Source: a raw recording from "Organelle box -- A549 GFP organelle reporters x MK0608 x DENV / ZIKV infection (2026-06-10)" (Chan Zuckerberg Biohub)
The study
Live A549 human lung adenocarcinoma cells carry one GFP organelle marker and one mCherry virus reporter. Wells are uninfected or infected with dengue or Zika virus, with the antiviral MK-0608 (blocks viral genome replication) or DMSO vehicle.

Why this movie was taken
It is one field of nine from uninfected wells with 30 uM MK-0608 (well 05), a drug-without-virus control in a systematic collection; it was not chosen for any event. Top left: GFP-SEC61B (endoplasmic reticulum), maximum projection that may not span the whole cell depth. Top right: label-free phase, one plane. Bottom left: mCherry pAL17, a Zika translocation sensor; from general knowledge, such sensors sit in the endoplasmic reticulum and move to the nucleus when cut by the viral protease. Bottom right: merge, GFP green, mCherry magenta. Spinning-disk confocal, 0.352 µm per pixel. Only 4 frames, at 0, 6, 12 and 18 h after the first frame, so cells can move, divide or detach unseen between them. Fluorescence is reduced in size, with gamma 0.7 and fixed contrast; bright parts can saturate. Bleaching, drift and focus are uncorrected.

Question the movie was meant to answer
Without virus but with MK-0608, what do the endoplasmic reticulum marker, the sensor's location and the cells look like over 18 h, and does anything change?

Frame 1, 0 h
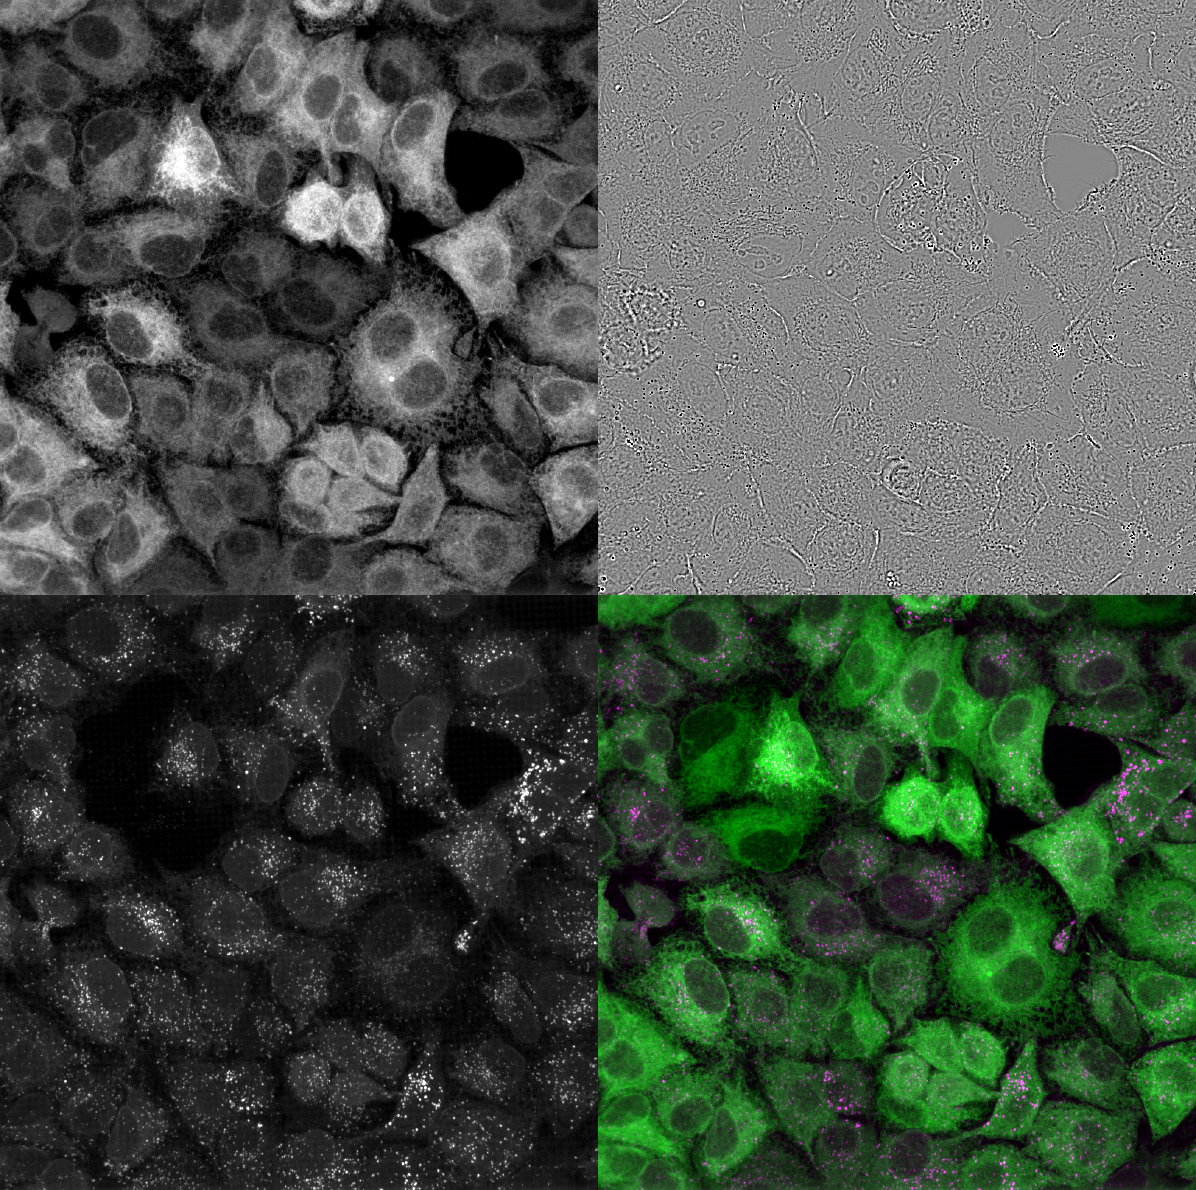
These A549 lung epithelial cells carry two reporters on one membrane system. GFP-SEC61B, a subunit of the translocon that threads new proteins into the endoplasmic reticulum (ER), marks the ER and the nuclear envelope continuous with it. The pAL17 sensor should stay tethered to the ER until Zika protease cuts it and frees mCherry to enter the nucleus. MK-0608 is a nucleoside analogue aimed at the viral RNA polymerase, so without virus this well tests whether the drug itself disturbs the ER, the sensor or cell survival.

The cells form a nearly confluent, spread layer with a few gaps. Their ER looks intact: dense around dark nuclei, sharp at nuclear rims and loosening into a lacy network at thin edges, clearest in a large cell with two nuclei. SEC61B level varies widely between neighbours, probably reflecting uneven transgene expression. At a small gap near the left edge, two dim, lobed cells with blebbing outlines join at a narrow bridge holding a bar of sensor. They are probably daughters finishing cytokinesis, though blebbing from stress is possible.

The sensor gives weak cytoplasmic and nuclear-rim signal plus many bright puncta, often clustered beside the nucleus. These are probably lysosomes or autophagic bodies, where mCherry resists acid (PMC3931630), though aggregates are possible. Diffuse signal over nuclei is about as strong as in nearby cytoplasm (median ratio near 0.9), partly perhaps projected ER, with no strong accumulation, as expected without protease. A few GFP-positive cells almost lack sensor, so they could not report cleavage.

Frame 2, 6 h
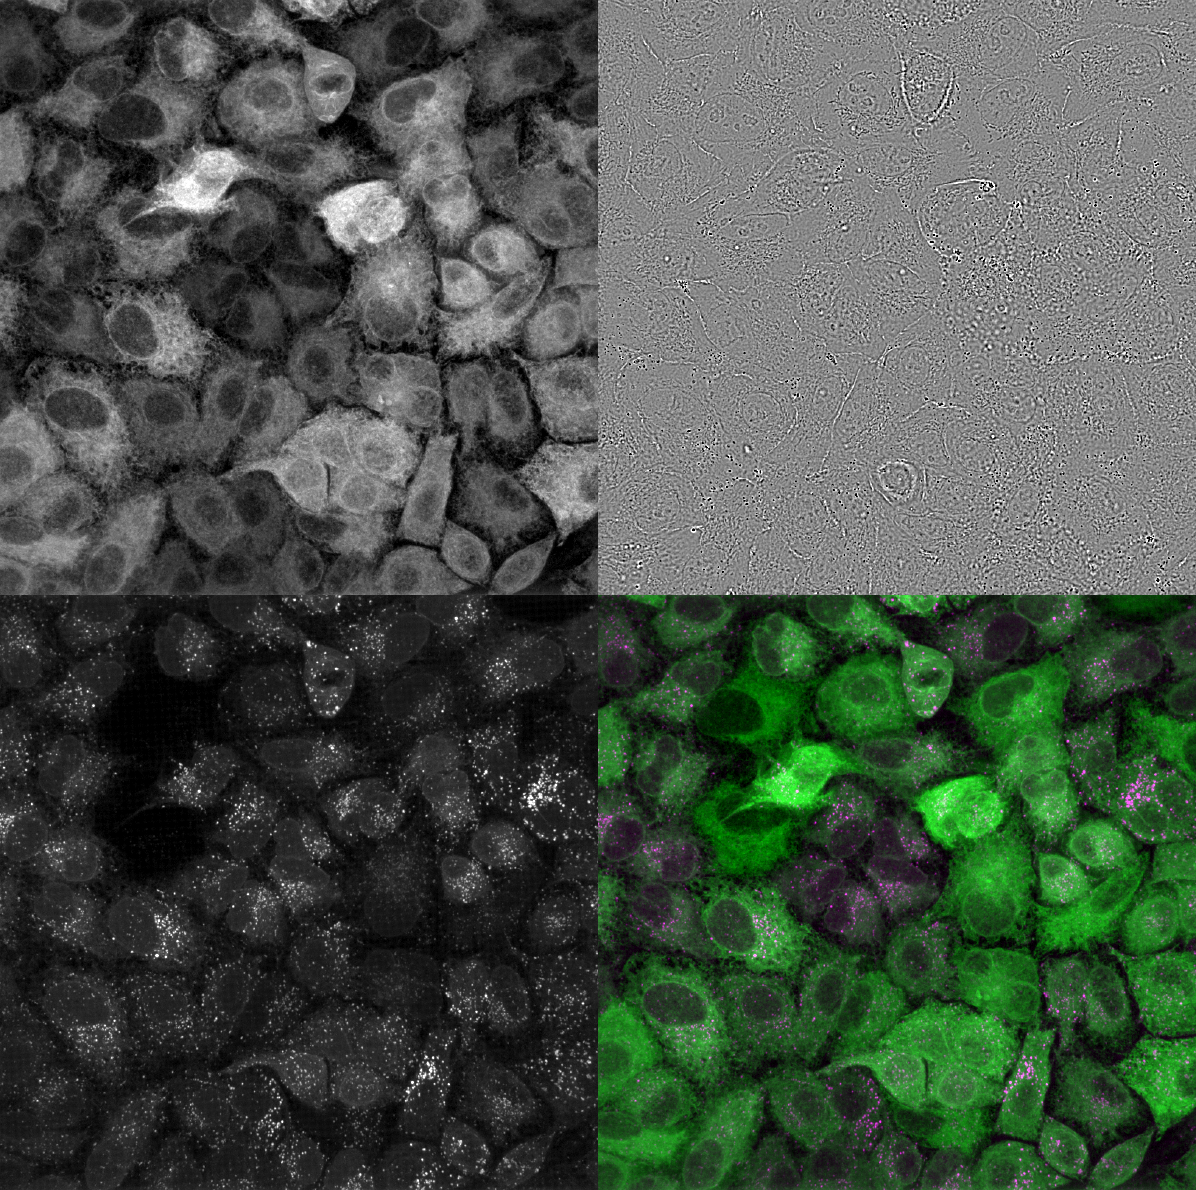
The cells stay motile and at least one is probably dividing, so six hours of imaging in MK-0608 have not visibly arrested this layer. Near the top, a compact, smooth-edged cell that stands out in phase has no SEC61B-outlined nucleus; instead a dark slit crosses its middle and excludes both reporters. This is probably a metaphase plate seen edge-on: in human cells the mitotic spindle occupies a zone free of ER and nuclear envelope (PMC10336565). It probably is the cell with strong diffuse sensor that lay there at 0 h. Small adjacent cells near the former gap could be recent daughters, but division was not seen.

The gap has filled, probably as neighbours spread and crawled in. The strong SEC61B expresser has elongated and reaches a thin process over a sensor-poor neighbour.

Where the large binucleate cell lay, two cells now share its weak, fine-grained sensor and bright SEC61B specks. One has a single large nucleus, the other at least two nuclear outlines. The binucleate cell has probably divided unseen and unevenly, since inherited marks fit better than replacement by migrants. Coarse phase granularity has appeared over the single-nucleus cell and its neighbours; it may be vesicles, or material above the focal plane.

Interphase ER remains lacy with intact nuclear rims, and the sensor remains punctate. Diffuse nuclear signal stays near the cytoplasmic level, giving no sign of cleavage.

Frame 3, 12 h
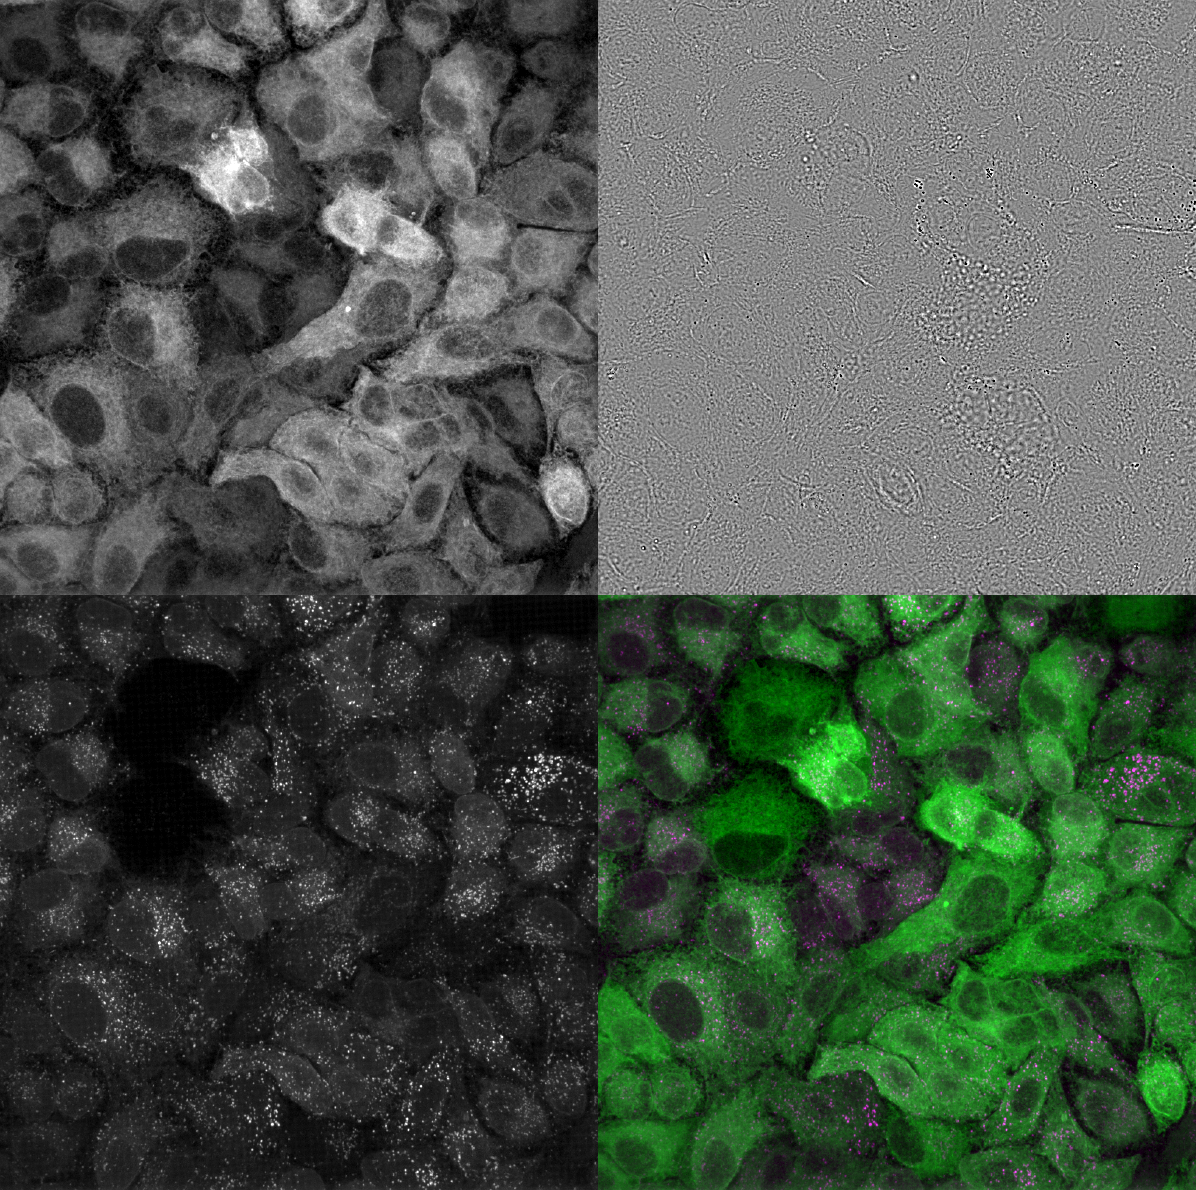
The layer keeps rearranging without visible loss of cells, and it still shows no drug-induced arrest. The compact cell with the slit-like exclusion is gone from its place. Spread cytoplasm with the same strong diffuse sensor lies there instead, as expected if it finished mitosis and respread, but I cannot count its daughters. The two strong SEC61B expressers that lay side by side at 0 h and were packed together at 6 h have slid apart again, so this is a lasting pair changing its contact, not a new division.

The other strong expresser has withdrawn its thin process and now sits between the two sensor-poor cells, which have spread wider. It has two lobes, so a second nucleus or cell is possible. A bright cell at lower right has rounded up around a clear nuclear rim, probably contracting, and a neighbour has stretched a long extension.

The phase granularity seen at 6 h is now coarser and forms two patches, over the two probable offspring of the binucleate cell: the single-nucleus one, and the other, which shows at least three nuclear outlines. Vesicles, lipid droplets or material raised above the focal plane could explain it; the ER there is not obviously swollen.

ER and nuclear rims otherwise look intact. The sensor stays punctate without nuclear accumulation; in the cell near the right edge with large puncta, these have shifted to one side of its two nuclei, consistent with organelle movement rather than cleavage.

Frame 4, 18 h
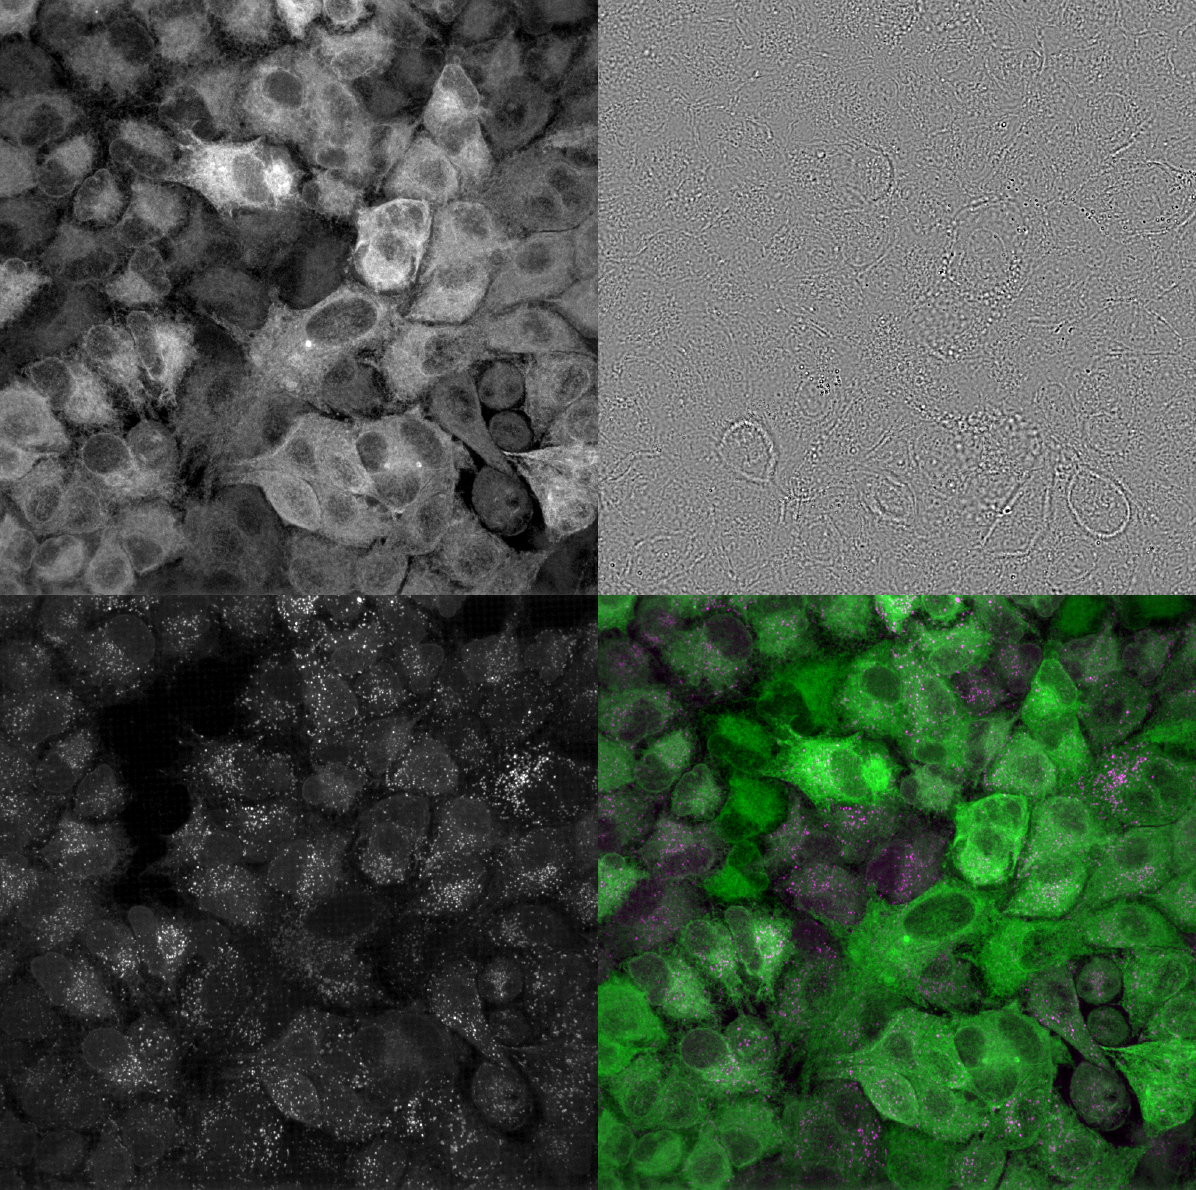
The layer appears to be still proliferating after 18 h in MK-0608: I count roughly 95 nuclei against roughly 65 at the start, although crowding by migration could contribute. Where two broad sensor-poor cells lay at 12 h, there are now about four smaller ones. Lack of the sensor serves as a natural lineage mark, so both cells probably divided unseen. Where the metaphase cell lay at 6 h, two adjacent cells with strong diffuse sensor and clear nuclei are now resolved, probably its daughters.

The strong SEC61B pair has packed together again into one compact body with at least two nuclear outlines. The other strong expresser has spread, with spiky edges that are probably protrusions or retraction fibres. The bright cell that was rounded at lower right has also respread.

Beside it, dim cells that were spread at 12 h have become three smooth, rounded bodies, leaving a new narrow gap around them. The small adjacent pair may be new daughters. The larger one lacks a clear nuclear rim and could be entering mitosis, but stress or loosening adhesion is possible, and no fragmentation is clear.

Phase granularity has weakened over the single-nucleus cell but persists over its multinucleate neighbour, whose nuclei surround a common centre rich in ER; this is not a general vacuolation. Interphase ER stays reticular with sharp nuclear rims. The sensor remains punctate, with nuclear signal still near the cytoplasmic level, so cleavage is not evident.

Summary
These uninfected A549 cells keep a continuous ER and nuclear envelope, marked by SEC61B, while moving and probably dividing in MK-0608. The sensor should stay tethered to that ER unless Zika protease frees mCherry to enter the nucleus. At 0 h the layer was nearly confluent, with lacy peripheral ER, sharp nuclear rims, a punctate sensor and one pair probably finishing cytokinesis. By 6 h neighbours had filled the main gap, one compact cell near the top had a reporter-excluding slit, probably a metaphase plate, and a large binucleate cell had apparently given rise to two cells, one multinucleate. Coarse phase granularity appeared over this region at 6 h, formed two patches at 12 h, then weakened over one and persisted over the other. By 18 h two sensor-poor cells had become about four, probably through unseen divisions, two sensor-rich cells lay where the metaphase cell had been, and dim cells at lower right had rounded, from mitosis, recent division or stress. Nuclei rose from roughly 65 to 95. Throughout, interphase ER stayed reticular and the sensor punctate, with diffuse nuclear signal close to the cytoplasmic level.

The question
Largely answered for the sensor, partly for the cells. All four frames show intact reticular ER and nuclear rims. Sensor signal over sampled nuclei stays at about 0.8 to 1.0 times that in nearby cytoplasm (medians), whereas in a Zika-infected DMSO field of the same dataset most nuclei light up by 18 h, about sixfold above cytoplasm in clearly positive cells. The sensor therefore can report cleavage, and none is evident here. The cells do change: they migrate, reshape and probably proliferate, which argues against complete arrest or widespread death. Uninfected DMSO fields also show mitosis, blebbing pairs, rounded cells, granular patches and multinucleate cells, so none of these is peculiar to the drug. Slower growth or a mild effect could still be missed, because the wells were not compared quantitatively. Six-hour gaps hide events, projected ER could mask weak nuclear signal, and sensor-poor cells cannot report cleavage.

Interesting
1. Sensor-poor cells remain sensor-poor from 0 to 18 h while increasing from two to about four. This suggests heritable silencing or loss of the reporter; moderately sure. Imaging every 10 minutes would confirm lineage; sorting the cells, then measuring transgene copies and transcripts, would separate loss from silencing.

2. A large binucleate cell at 0 h is replaced by 6 h with one cell holding a single large nucleus and one with several nuclei, both carrying its fine, weak sensor and bright SEC61B specks. It may have divided with an abnormal spindle, leaving one multinucleate daughter; moderately sure of the lineage, less of the mechanism. Imaging every 10 minutes with labelled chromosomes and centrosomes would test this. In a DMSO control, counting such divisions would show whether the drug matters.

3. The compact SEC61B-positive island at lower centre stays cohesive while its neighbours rearrange, and one cell there keeps a ring-like phase outline in all frames. It may be a clonal colony with a raised or engulfed cell; low confidence. Z-stacks with membrane and E-cadherin labelling would test this.

